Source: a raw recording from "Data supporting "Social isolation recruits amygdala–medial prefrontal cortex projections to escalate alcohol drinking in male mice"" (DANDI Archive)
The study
The authors image neurons of the basolateral amygdala or medial prefrontal cortex in freely moving male mice, before or during social isolation, in a cued two-bottle drinking task or a resident-intruder task. They ask how isolation and the amygdala-prefrontal pathway affect alcohol drinking and neural responses to alcohol and social contact.

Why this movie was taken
It is one of many recordings, not selected for its content, and may be uneventful. It shows trial 9 of 30 before isolation, with 15% alcohol and water both offered, in mouse Cohort10-M2-1 (P55). The basolateral amygdala is imaged by one-photon miniscope through a GRIN lens; GCaMP7f brightens when a neuron is active. Left: background-filtered fluorescence. Right: each pixel minus its 25th percentile in this clip (a difference, not dF/F). The clip runs 0 to 59.7 s in 200 frames, about 0.3 s apart, each averaging 3 raw frames. The cue light at 9.8 s signals about a minute of access; 4 water licks are recorded from 35.6 to 36.7 s and no alcohol licks. No motion or bleaching correction was added; the scale is not recorded, and the view may be rotated or mirrored.

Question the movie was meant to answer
Does activity of amygdala neurons change around the cue or the licks, and if so, where and when?

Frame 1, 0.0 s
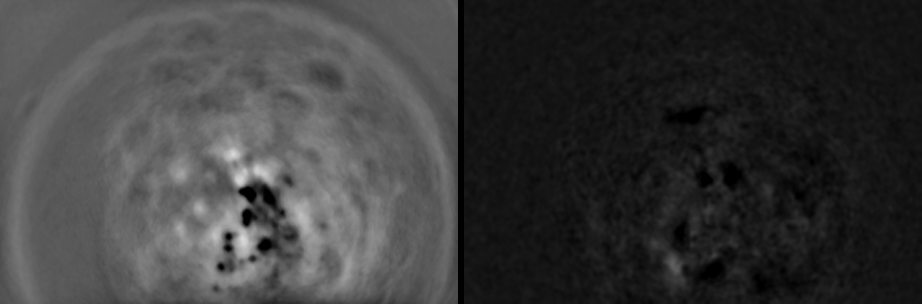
The basolateral amygdala is mostly quiet ten seconds before the cue, with one possible exception: a small patch near the lower rim of the imaged tissue sits modestly above its own low baseline, probably one neuron or a few overlapping ones with raised calcium. In this region, excitatory principal neurons, held in check by local interneurons, combine sensory input with learned value and send the result to targets including the prefrontal cortex. When a neuron fires, calcium enters through voltage-gated channels and binds GCaMP7f, so its fluorescence rises quickly and decays over roughly a second or more; single spikes are not resolved here. Only a sparse subset is usually active at once. The trial asks whether the cue, which predicts access to alcohol and water, or later water licking recruits any of these cells.

In the filtered image, hazy bright patches near the centre are probably labelled somata, blurred by out-of-focus tissue, while the sharp dark bodies beside them are more likely absorbing material such as blood or debris than silent neurons. The dark spots in the difference view are below their 25th percentile: those places may brighten later through activity, but small brain movements could do the same.

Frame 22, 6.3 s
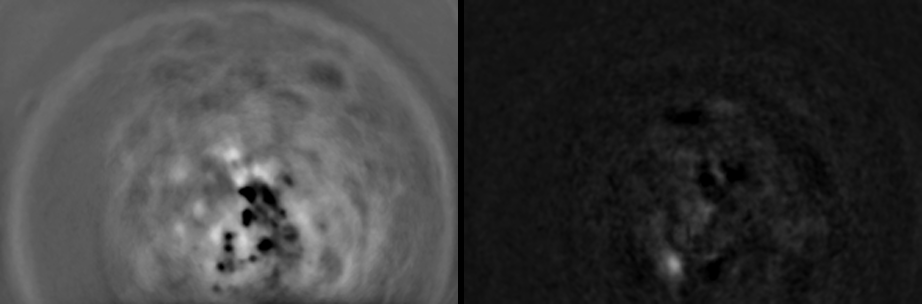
A small group of cells, or a single neuron, near the lower rim is now clearly active before the cue, which strengthens the earlier tentative reading. Its GCaMP7f signal climbs over roughly the first four seconds, roughly doubling, holds through 5.4 s and is slightly weaker by 6.3 s, while staying in the same place. A single brief burst should have largely decayed by then, so the cell is probably firing repeatedly, with each new calcium entry arriving before the last is cleared. Because the cue has not yet come on, this is ongoing activity, perhaps tied to arousal, movement or anticipation, none of which can be seen here.

A second site, between this cell and the absorbing bodies, is probably starting to fire as well: the compact dark spot there fills in from about 5.7 s and is above its low reference by 6.3 s. The absorbing bodies stay put to well under a tenth of a soma's width, so tissue displacement is an unlikely cause. A fainter, broader glow beside the bodies, from about 4.2 s, could be out-of-focus cells or neuropil. Most of the field remains quiet, consistent with sparse recruitment.

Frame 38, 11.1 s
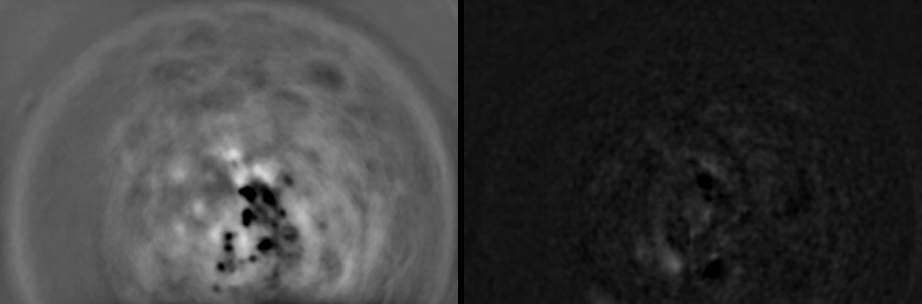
The site between the lower-rim cell and the absorbing bodies fires a brief bout before the cue, and as the cue comes on a different group begins to rise. The first site, probably one neuron, peaks at 7.2 s, is already weaker at 7.8 s and is nearly back down by 11.1 s. This fast rise and slower fall fits a short burst, after which pumps and buffers clear the calcium and GCaMP7f releases it. The lower-rim cell fades in place from about 5.4 s, so its firing is probably slowing; the cue at 9.8 s cannot have started that fade.

Along the border between the bright central patches and the large absorbing bodies, one source starts to brighten at about 9.6 s, within a frame of the cue and possibly just before it. A second, beside it, follows from about 10.8 s. Both are still faint at 11.1 s because they began well below their 25th percentile, but they are clearly above their own pre-cue level. They could be responding to the light, or to movement or attention at trial onset. The absorbing bodies scarcely move over these seconds, which favours calcium over tissue motion.

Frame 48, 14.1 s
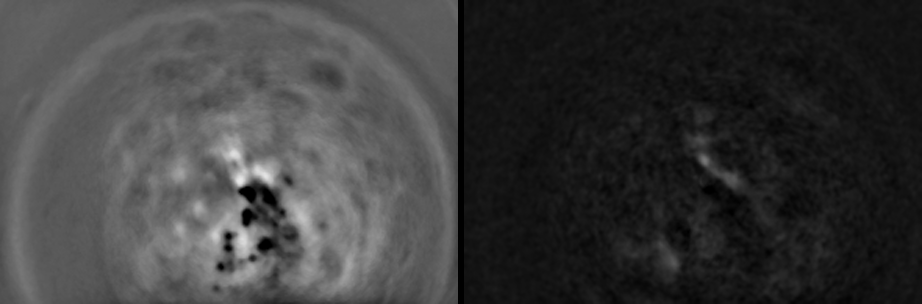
Several neurons or small clusters are recruited together in the first four seconds after the cue. A compact spot on the border between the bright central patches and the absorbing bodies brightens steeply from 11.1 s and peaks near 13 s. The outer source, which began to rise around the cue, keeps climbing to 14.1 s, and the two together form the curved band. From about 12 s smaller rises join: one just beside the spot, one near the lower rim and a diffuse patch farther out, where dark low spots fill in. Before the cue, sites rose mostly one at a time.

Movement is a poor explanation. To make the spot, the tissue would have to shift by about a third of a soma, yet the edges of the absorbing bodies hold still to a few hundredths of one, and the spot stays in place. In other mice, basolateral amygdala principal neurons come to respond to a cue that predicts reward (PMC7529459), and this fits. But this is one trial, and the mouse's orienting or approach could drive the same cells.

The lower-rim cell goes on fading slowly without a new burst, so recruitment is selective.

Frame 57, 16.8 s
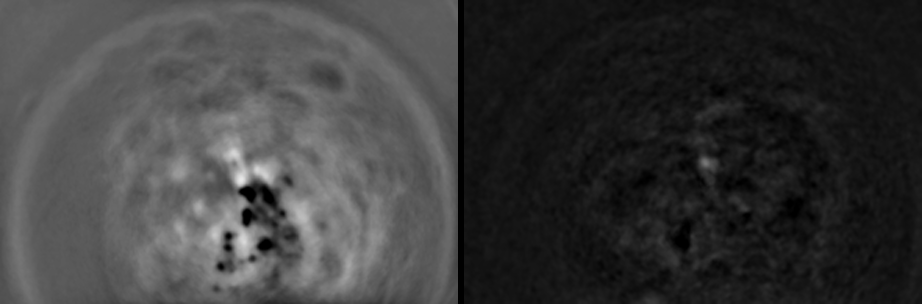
Amygdala activity contracts four to seven seconds after the cue, and no new cell clearly switches on until the end of the interval. The two parts of the curved band behave differently, as separate cells would. The outer source, nearest the absorbing bodies, peaks around 14.4 s and loses more than half its rise by 16.8 s, so its firing has probably stopped. The other end remains a compact spot in the same place, only slightly below its peak, probably sustained by repeated firing. A shift of the tissue should have changed both ends together, and the edges of the absorbing bodies remain where they were.

The lower-rim cell has lost most of its pre-cue rise by 16.8 s in one long, smooth decline, which suggests gradually slowing firing. The neighbouring dark patch deepens because the site that fired briefly at 7 s has returned to its low resting level. That return is not evidence of inhibition.

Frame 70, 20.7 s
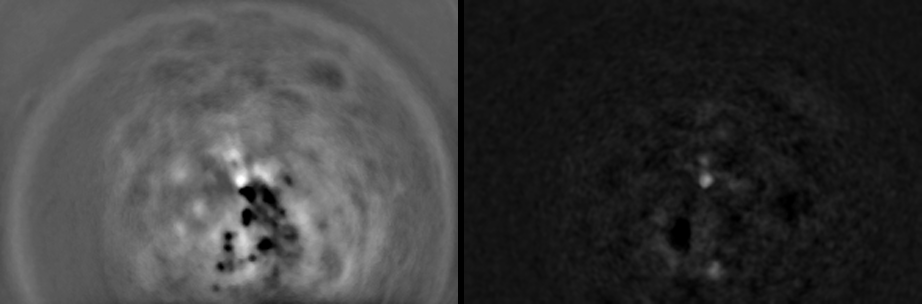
Activity moves to a neuron beside the fading spot, close to the absorbing bodies. The spot left from the band declines slowly in place, while this second source, which had made a small step up about 2 s after the cue, climbs strongly from about 17 s, is the brighter by 18.6 s, and rounds to a soma-like shape by 20.7 s. Its matching patch in the filtered image brightens too. Calcium that keeps rising for over three seconds implies repeated firing, and a stable round spot is hard to explain by a tissue shift.

A separate source near the lower rim, on the far side of the small absorbing bodies, climbs from about 18.6 s, is visible by 20.1 s and is stronger by 20.7 s, probably another neuron starting to fire. It too had risen slightly about 2 s after the cue. These main climbs come seven to nine seconds after the cue and well before any lick, so neither is time-locked to them.

The dark oval nearby persists. It marks the neuron that fired briefly before the cue and is now silent; inhibition can't be inferred.

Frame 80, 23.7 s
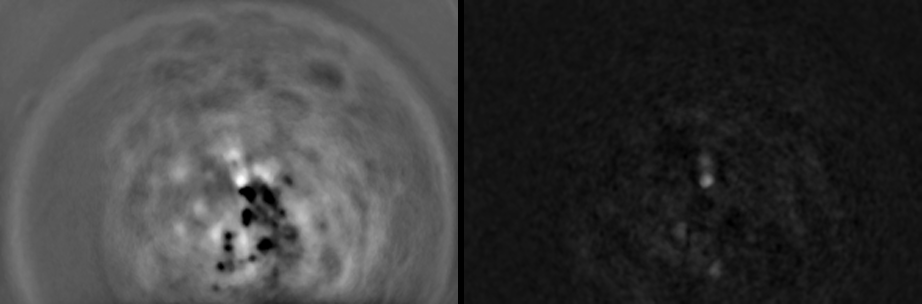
The neuron, or small cluster, beside the small absorbing bodies resumes firing about 13 s after the cue. The deep, oval deficit there is still strong at 22.2 s, fills in through 22.8 and 23.1 s, and is slightly above its low reference by 23.7 s. Renewed calcium entry could raise GCaMP7f this quickly, and this is the same place that fired a short bout at about 7 s, before the cue. The other active sources and the absorbing bodies keep their position, so a shift of the field is unlikely. The earlier dimming reads as a silent interval between bouts and still isn't evidence of inhibition.

The round neuron by the large absorbing bodies stays bright in place, so repeated firing probably continues, while the fading spot beside it remains weakly active. The lower-rim source that rose around 20 s fades slowly, suggesting its firing is easing. None of these changes is time-locked to the cue, and licking is still about 12 s away.

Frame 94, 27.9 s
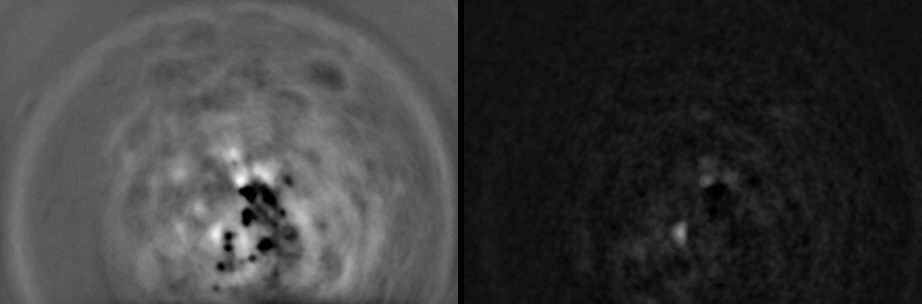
The neuron or small cluster beside the small absorbing bodies becomes the most active source in the field, about 15 s after the cue and 10 s before licking. It lies at the site of the former oval deficit: barely above baseline at 23.7 s, it climbs to a peak near 25.2 s, then stays bright in place with only slight dimming. That course supports the idea of a cell resuming activity, more strongly than in its bout at 7 s, with repeated firing probably sustaining its calcium. Its straight edge faces the absorbing bodies, which probably mask part of it.

Activity elsewhere eases. The round neuron fades gradually, and the lower-rim source that rose around 20 s has lost about half of that rise by 26.4 s. The source across from the round neuron, which formed the outer end of the band after the cue, becomes active again, peaking near 26 s and weakening by 27.9 s. Its return to the same place, while the absorbing bodies hold still, favours a neuron firing in separate bouts over movement at their edge.

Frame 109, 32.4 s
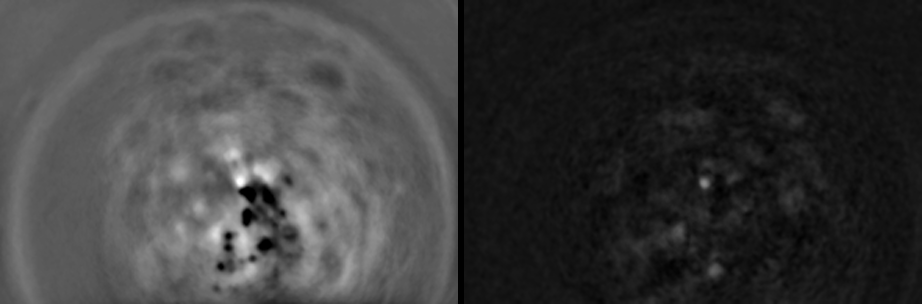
Activity is handed between individual neurons, while the field as a whole stays sparse. The neuron beside the small absorbing bodies stays strong to about 28.8 s, then dims in place over the next 3 s without going silent, so its firing is probably slowing. Meanwhile the round neuron at the edge of the large absorbing bodies, fading in the previous interval, recovers from 29.4 s and is among the brightest sources by 30.9 s. Its filtered-image patch brightens too, and it keeps its position and shape, which favours renewed firing over movement.

The lower-rim source that was active around 20 s, never fully silent since, climbs again from about 29 s to a peak near 31.2 s and remains raised, probably through repeated firing. It begins almost 7 s before the first lick, so it can't be a response to drinking.

From 30.6–31.8 s faint, broad glows appear elsewhere, one beyond the large absorbing bodies, and the source across from the round neuron starts to recover. The glows may be out-of-focus cells or neuropil becoming active before the licks.

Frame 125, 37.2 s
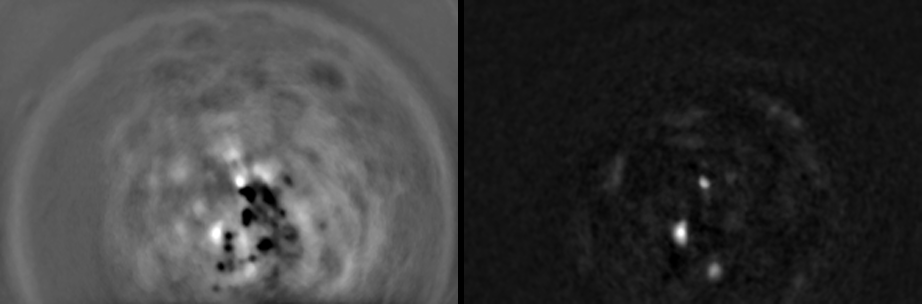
The neuron or small cluster beside the small absorbing bodies becomes strongly active around the water licks, the first clear lick-associated change in this trial, but much of the rise comes before them. After dimming to a low level near 34 s, it climbs steeply from 34.8 s and has gained about half its height by 35.4 s, just before the first lick at 35.6 s. It keeps brightening to 37.2 s, just after the last. Its filtered-image patch brightens too. Repeated firing probably outpaces calcium clearance. So approach or anticipation probably starts this bout, with licking or water taste possibly prolonging it. The same site was active near 25 s without licks, so it isn't lick-specific, and one bout can't rule out coincidence.

The lower-rim source also strengthens from 35.7 s, closer to the first lick, and the round neuron rises with it. The source across from it, active again at 33–34 s, weakens by 37.2 s, so recruitment remains selective. Faint arcs that strengthen in the outer field from about 33 s are probably out-of-focus cells: GRIN lenses blur cells far from their axis (PMC12048154), and the tissue barely shifts.

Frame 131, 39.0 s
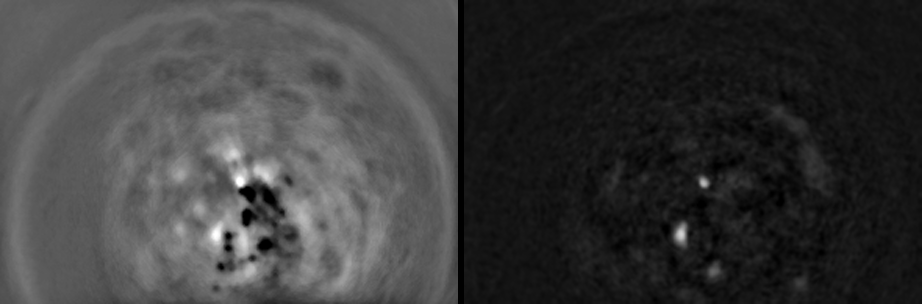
The lick-associated response passes its peak soon after drinking stops, and calcium begins to clear from two sources that had risen with it. The neuron or small cluster beside the small absorbing bodies is brightest at 37.2–37.5 s, within a second of the last lick, then dims gradually in place but is still the strongest source at 39.0 s. So slow a fall suggests that firing has eased rather than stopped, although a large calcium load and slow release from GCaMP7f could also prolong it. The lower-rim source weakens over the same period, while the round neuron stays almost steady, so the decline isn't a field-wide loss of signal.

A faint, broad glow beside the round neuron, over the absorbing bodies, becomes clearer from 38.1 s, possibly out-of-focus cells or neuropil. The outer arcs change in opposite directions, one fading as the other strengthens. Tissue movement is too small to produce this, so it more likely reflects blurred cells or neuropil changing activity at different times.

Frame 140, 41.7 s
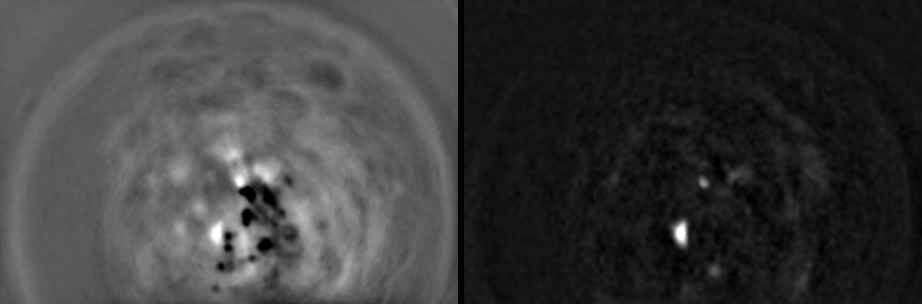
The neuron or small cluster beside the small absorbing bodies fires strongly again about 3 s after the last lick, so its calcium decay is interrupted rather than completed. It dims to about 39.3 s, turns upward by 39.9 s, climbs steeply through 40.8 s and stays high to 41.7 s, above its level around the licks. Its filtered-image patch brightens too, and its position and straight edge are unchanged, which favours a new run of firing over movement. With no lick recorded here, this weakens the case that drinking itself drove the earlier rise. The cell may follow a slower state, such as arousal, movement or lingering near the spouts, or simply fire in recurring bouts.

The round neuron and, from about 40.5 s, the lower-rim source fade, probably as their firing eases, so the three sources that rose around the licks no longer change together. The source across from the round neuron recovers from about 40.5 s, at the place where it was active after the cue, so the glow there is probably that neuron firing again rather than tissue movement.

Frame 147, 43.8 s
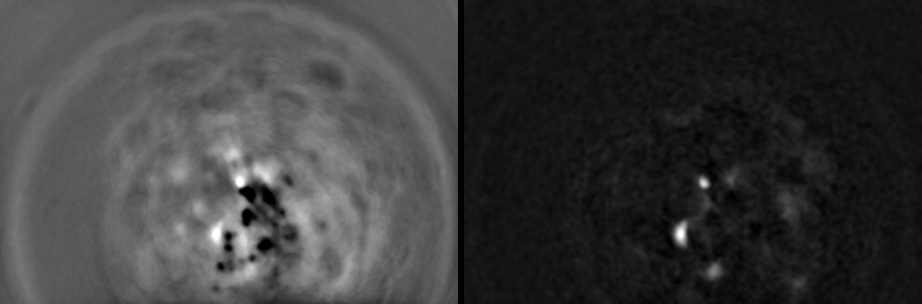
Activity shifts back from one dominant site to several, about 6–7 s after the last lick. The neuron or small cluster beside the small absorbing bodies holds its calcium high to about 42.6 s, then dims slightly while remaining the brightest source, so its firing is probably easing. The round neuron and the lower-rim source both strengthen by 43.2 s and stay raised in place, probably through renewed firing, and the source across from the round neuron remains active. The three sources that rose around the licks therefore rise together in some bouts and separately in others, which suggests partly shared input rather than one common drive locked to licking.

Beyond the large absorbing bodies, a broad glow appears at about 42 s, grows to about 43.5 s and then holds. It returns where a similar glow stood around 32–35 s, and its soft outline and steady position fit an out-of-focus cell or neuropil. A faint strand below the round neuron, visible from 43.2 s, is probably neuropil or a process; it follows the absorbing bodies' edge, but that edge has hardly moved.

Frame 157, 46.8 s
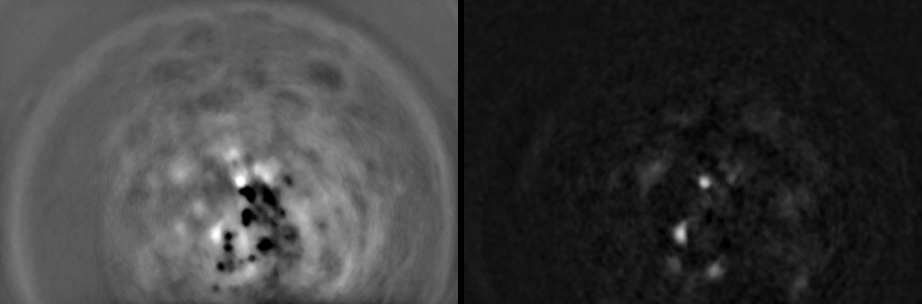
Activity in the amygdala redistributes gradually 7–10 s after the last lick, with the dominant site easing while weaker ones join. The neuron or cluster beside the small absorbing bodies dims slowly in place to about 46.5 s yet stays bright. This decline is slower than clearance after a single burst would usually be, so firing probably tapers rather than stops. The round neuron dips slightly, then is rounder and a little brighter by 46.8 s, and the lower-rim source stays raised, easing late, so both probably keep firing.

The lower-rim cell that was active at the start of the trial, before the cue, returns: a faint compact source appears at its exact place at 45.9 s and is clear by 46.8 s. It had been near its lowest level since about 25 s, apart from a brief flicker near 43 s, so the same neuron probably fires before the cue and again late in the access period. A broad glow also builds from about 44.7 s on the side of the round neuron away from the large absorbing bodies, while the glow beyond those bodies fades after about 44.1 s. Out-of-focus cells or neuropil could trade activity this way. Neither onset follows a recorded lick.

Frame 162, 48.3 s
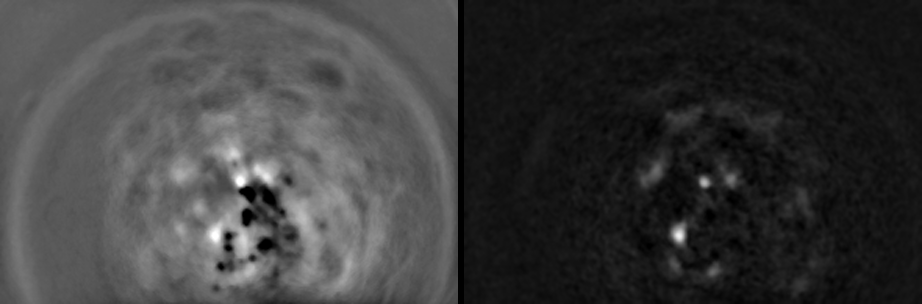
The neuron or cluster beside the small absorbing bodies resumes stronger firing about 10 s after the last lick, so its slow decline ends without reaching baseline. Its calcium turns upward from about 46.8 s and is still rising at 48.3 s, again with no recorded lick, which fits recurring bouts better than a drinking-specific response.

The source across from the round neuron strengthens from 47.1 s and peaks by about 48 s, probably through renewed firing. The lower-rim cell from the start of the trial peaks near 47.7 s and then falls, while the round neuron and the other lower-rim source dim in place. These opposite changes are hard to explain by a field-wide brightness change and suggest that neighbouring cells receive partly separate drive.

The broad glow on the round neuron's other side condenses into an elongated patch, possibly out-of-focus cells. Faint arcs strengthen beyond it at the same time. The tissue stays nearly still, so these too are more likely blurred cells or neuropil than movement.

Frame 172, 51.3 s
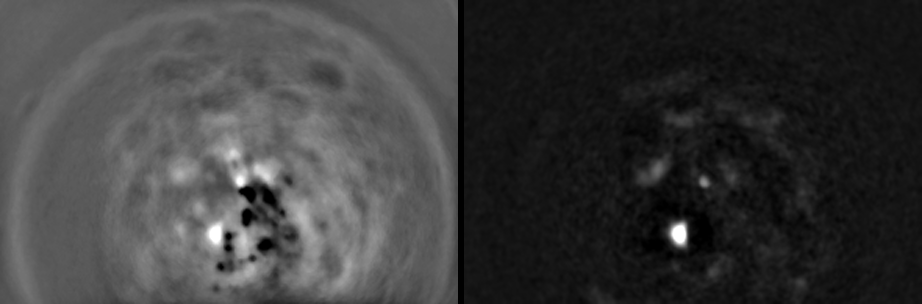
The neuron or cluster beside the small absorbing bodies moves into a much stronger bout of firing, about 12–15 s after the last lick. Its calcium signal continues its slow rise to 49.2 s, then climbs more steeply from 49.5 s, and its unmasked rim is still brightening at 51.3 s although its core saturates the display. Its filtered-image patch brightens in the same place, and its straight masked edge stays put, so movement is an unlikely main cause. A rise spread over at least 2 s suggests sustained or accelerating firing, with calcium entering faster than it is cleared. A bout this strong without recorded licks further weakens the link between this cell and drinking.

The dark ring that forms around it is probably produced by the background filter, not inhibition of surrounding cells. That could also exaggerate the fading of the two faint sources near the lower rim. The source across from the round neuron, farther away, also weakens by 51.3 s, so its firing probably eases. The round neuron dims only slightly, and the elongated patch persists.

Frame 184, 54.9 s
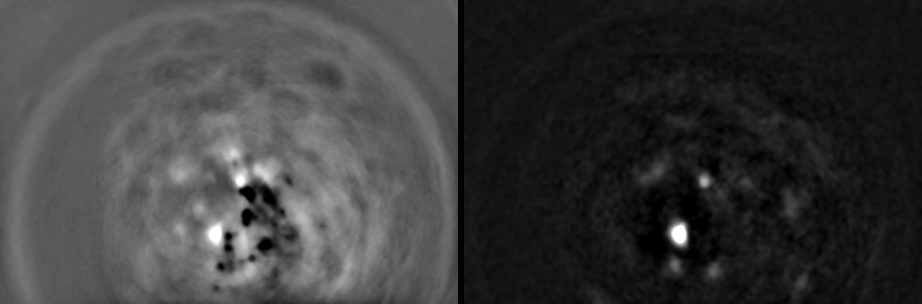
The strongest neuron or cluster, beside the small absorbing bodies, keeps its calcium high for another 3.6 s, so firing probably continues well beyond a single burst. Its core saturates the display, but its unsaturated rim brightens to about 53 s and is already fading by 54.9 s, so the bout crests here. The peak is well above the one around the licks.

Two weaker sources near the lower rim join it in sequence. The lower-rim cell from the start of the trial re-emerges at 52.5 s, strengthens to about 54.3 s and then roughly holds; the other lower-rim source, which rose around the licks, sharpens into a compact spot only by 54.9 s. The first rises despite the persistent dark ring around the dominant site, which favours renewed calcium entry over a filter effect. The round neuron gradually brightens in place as the elongated patch fades, again suggesting partly separate drive.

Farther out, beyond the large absorbing bodies, a diffuse patch appears by 54.3 s and grows slightly, at the place of the glow seen near 43 s, possibly out-of-focus cells. This recruitment comes 16–18 s after the last recorded lick, so drinking is an unlikely direct trigger.

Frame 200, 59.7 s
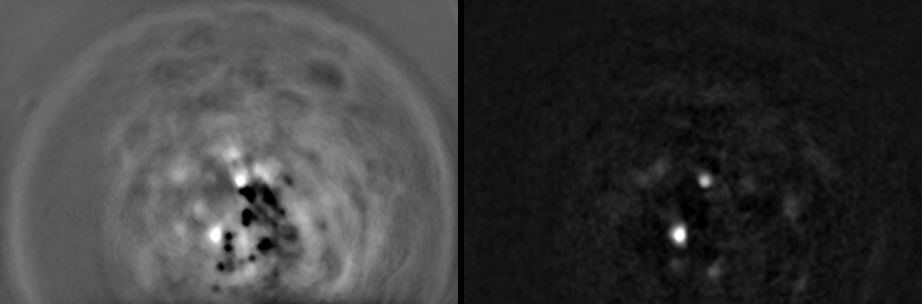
The strongest neuron or cluster, beside the small absorbing bodies, winds down as the clip ends, 18–23 s after the last lick. Its bright area shrinks gradually in place, continuing a decline that began near 53.5 s behind its saturated core, and its patch in the filtered image dims too, so calcium is clearing faster than it enters. At 59.7 s it is still the brightest source, at about its level around the licks, which suggests firing is tapering rather than stopping. The dark ring around it shallows in parallel, as a filter effect should.

Its two lower-rim companions also ease, but not together. The cell from the start of the trial is already fading at 55.2 s, even as the ring weakens, which favours falling activity; the other brightens to about 56 s before fading. The round neuron brightens to about 56 s, its highest level of the trial, and then declines only slightly, probably through continued firing.

Across this trial, then, several sites rose within about 2.5 s of the cue, but one trial can't show that the cue caused it. The lick-associated rise began before drinking and recurred, more strongly, without licks, so arousal, movement or spontaneous bouts remain plausible drivers.

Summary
Basolateral amygdala neurons fire in sparse, shifting subsets, and GCaMP7f reports the calcium that enters as they do. Before the cue, one lower-rim cell was active, peaking at about 5 s and fading slowly, and the site beside the small absorbing bodies fired briefly at about 7 s. Around the cue at 9.8 s a different group rose along the border of the large absorbing bodies, with smaller rises nearby by 12 s. The round neuron there climbed further from about 17 s. The neuron or cluster beside the small absorbing bodies, silent again by 18 s, became active from about 23 s and then fired in recurring bouts. It rose around the water licks (35.6–36.7 s), again at about 41 s, and most strongly from 46.8 s to a peak near 53 s. The round neuron and a lower-rim source sometimes rose with it and sometimes did not. Partly shared input, perhaps reflecting arousal or movement, could explain this, with repeated firing probably sustaining each plateau. Most of the imaged tissue stayed quiet, and it moved very little.

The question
The movie answers partly. Around the cue, activity did change: one source began to rise at about 9.6 s, within a frame of the cue and possibly just before it, a neighbouring spot followed from about 10.8 s and peaked near 13 s, and the round neuron, a lower-rim source and a diffuse patch joined by about 12 s. Of the sites followed, more rose together then than at any other time, though smaller joint rises came without a cue. Movement is too small to explain it. In other mice these neurons come to respond to reward-predicting cues (PMC7529459), but one trial cannot separate the cue from orienting or chance. Around the licks, the neuron or cluster beside the small absorbing bodies rose steeply from 34.8 s, gained about half its height before the first lick and peaked at 37.2–37.5 s, while a lower-rim source strengthened from 35.7 s and the round neuron with it. Larger activity near 53 s had no recorded licks. The response is therefore lick-associated, not shown to be lick-driven. One four-lick bout cannot separate approach, taste and coincidence.

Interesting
First, three sites (the round neuron, the source across from it and the second lower-rim source) sat at their lowest level before the cue, rose within about 2.5 s of it and stayed above their pre-cue level for the rest of the clip, while the early lower-rim cell faded. The cue may switch the population into another state. My confidence is moderate in the step and low in its cause, since slow focus or baseline drift could add to it; averaging aligned traces over all 30 cues would test it.

Second, the early lower-rim cell returned at the same place at 45.9 s and again at 52.5 s. One neuron probably fires in different contexts, perhaps with a recurring state. I am confident of the location, less so of cell identity; source extraction and synchronized behaviour video would help.

Third, the dominant site's bouts, peaking at about 7, 25, 37, 42 and 53 s, grew progressively stronger. This could reflect rising arousal, waiting or continued access to the spouts. The brightening is clear, its cause unknown; compare lick-free trials, pupil size or locomotion, and check for focus drift.

